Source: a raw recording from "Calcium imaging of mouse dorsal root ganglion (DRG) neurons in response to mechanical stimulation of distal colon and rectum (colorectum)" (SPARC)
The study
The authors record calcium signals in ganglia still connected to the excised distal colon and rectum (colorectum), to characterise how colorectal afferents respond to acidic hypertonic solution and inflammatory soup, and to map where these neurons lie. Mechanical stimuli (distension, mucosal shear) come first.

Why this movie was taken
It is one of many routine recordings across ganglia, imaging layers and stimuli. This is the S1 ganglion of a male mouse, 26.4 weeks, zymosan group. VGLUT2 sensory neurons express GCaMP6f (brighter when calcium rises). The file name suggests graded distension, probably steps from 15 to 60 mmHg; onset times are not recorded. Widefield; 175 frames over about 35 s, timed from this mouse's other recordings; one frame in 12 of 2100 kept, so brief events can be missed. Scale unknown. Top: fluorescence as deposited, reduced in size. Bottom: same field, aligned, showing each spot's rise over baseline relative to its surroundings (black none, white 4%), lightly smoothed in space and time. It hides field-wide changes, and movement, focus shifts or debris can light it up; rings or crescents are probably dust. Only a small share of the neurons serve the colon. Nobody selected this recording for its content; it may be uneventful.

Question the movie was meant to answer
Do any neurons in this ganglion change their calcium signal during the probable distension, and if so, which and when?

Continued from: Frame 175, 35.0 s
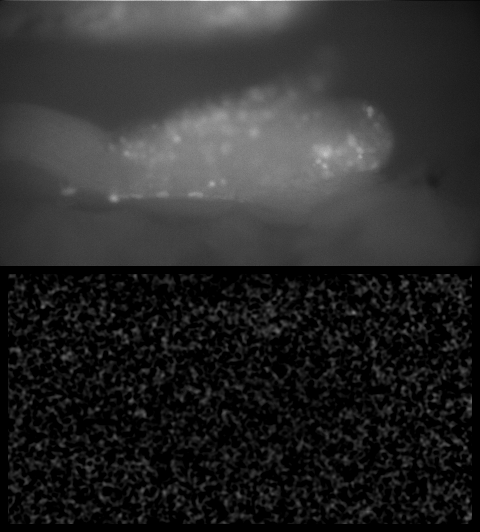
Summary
The S1 ganglion holds sensory somata whose peripheral axons include some from the colorectum. Stretch of the gut wall should trigger spikes, and spikes invading a soma should admit calcium and brighten GCaMP6f.

One dim mid-ganglion soma brightened by about 1.7% at 3.0 s and recovered within about a second. It was probably spontaneously active, because it preceded any probable step and the same spot was fading from a similar level when the shear recording of this ganglion began. Otherwise the neurons stayed quiet to about 12 s. A faint elevation shared by many somata was a baseline offset, since their own fluorescence was flat.

The ganglion was then moved in three episodes: a kick at about 13 s with slight loss of focus until 17.3 s, a held displacement from 19.5 to 24.1 s, and a larger one from 25.9 to 30.6 s. Many somata lost contrast, more at each episode (21, 46 and 66 of 95 by over 0.5%), so the tissue also moved in depth. Crescents, which sit at the same places in an L6 recording and are therefore fixed dust, rose and faded with these shifts. By 35.0 s the ganglion was quiet, with no clear afterglow.

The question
I saw no neuron whose calcium clearly changed with distension. Onset times are not recorded, but the steps can probably be placed. L6 afferents in this mouse respond in four episodes of about 5 s, near 6.3, 13, 19.3 and 25.8 s, and the last three match the movements here. Earlier work gave 5 s steps of 15, 30, 45 and 60 mmHg (PMC6513768). On that reading no measured soma gained more than 0.5% in the first step. In the last three, the only clear gain away from dust was in the compact body near the tapering end (about 1, 3 and 4%). It sharpened as it brightened and fell with each release, and at another focal depth its neighbours brightened more than it did, so focus is likelier than firing.

Strong, lasting activation of in-focus somata, such as the 4 to 8% rises in L6, is therefore unlikely. Weak, brief, deep or movement-masked firing cannot be excluded, least of all in the last step. A lack of responders here is not surprising: in earlier work only 8.3% of recorded colorectal afferents were in S1 (PMC6513768).

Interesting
1. The soma active at 3 s appears active in two recordings without a gut stimulus at that moment. I am fairly sure of the transient, less sure that it is the same cell, because dust lies beside it. In vivo, about 10% of DRG neurons were spontaneously active in control mice and 32% a day after inflammation (PMC11017743). Record unstimulated ganglia from saline and zymosan mice, then block the nerve with lidocaine.

2. The ganglion moves with the probable pressure steps, often with a kick one way before a hold the other way. A pull through the nerve is likely. Gut contraction is less likely if the bath contained nifedipine, as in the group's earlier work (PMC6513768). Record pressure and gut video simultaneously, or pin the nerve.

3. Bright, partly flattened bodies line the margin opposite the main cell-rich one. They could be neurons at the edge, or autofluorescent capsule or immune cells. Identity is uncertain; the alignment is clear. Test with high potassium, a second emission channel, and neuronal and macrophage staining.

4. Several somata, especially at the rounded end, stay much brighter than others without visible transients. Strong expression or shallow depth is likeliest; raised resting calcium from injury or inflammation is possible, with low confidence. Compare with a calcium-independent co-reporter, calcium-free and ionomycin calibration, and saline-treated mice.

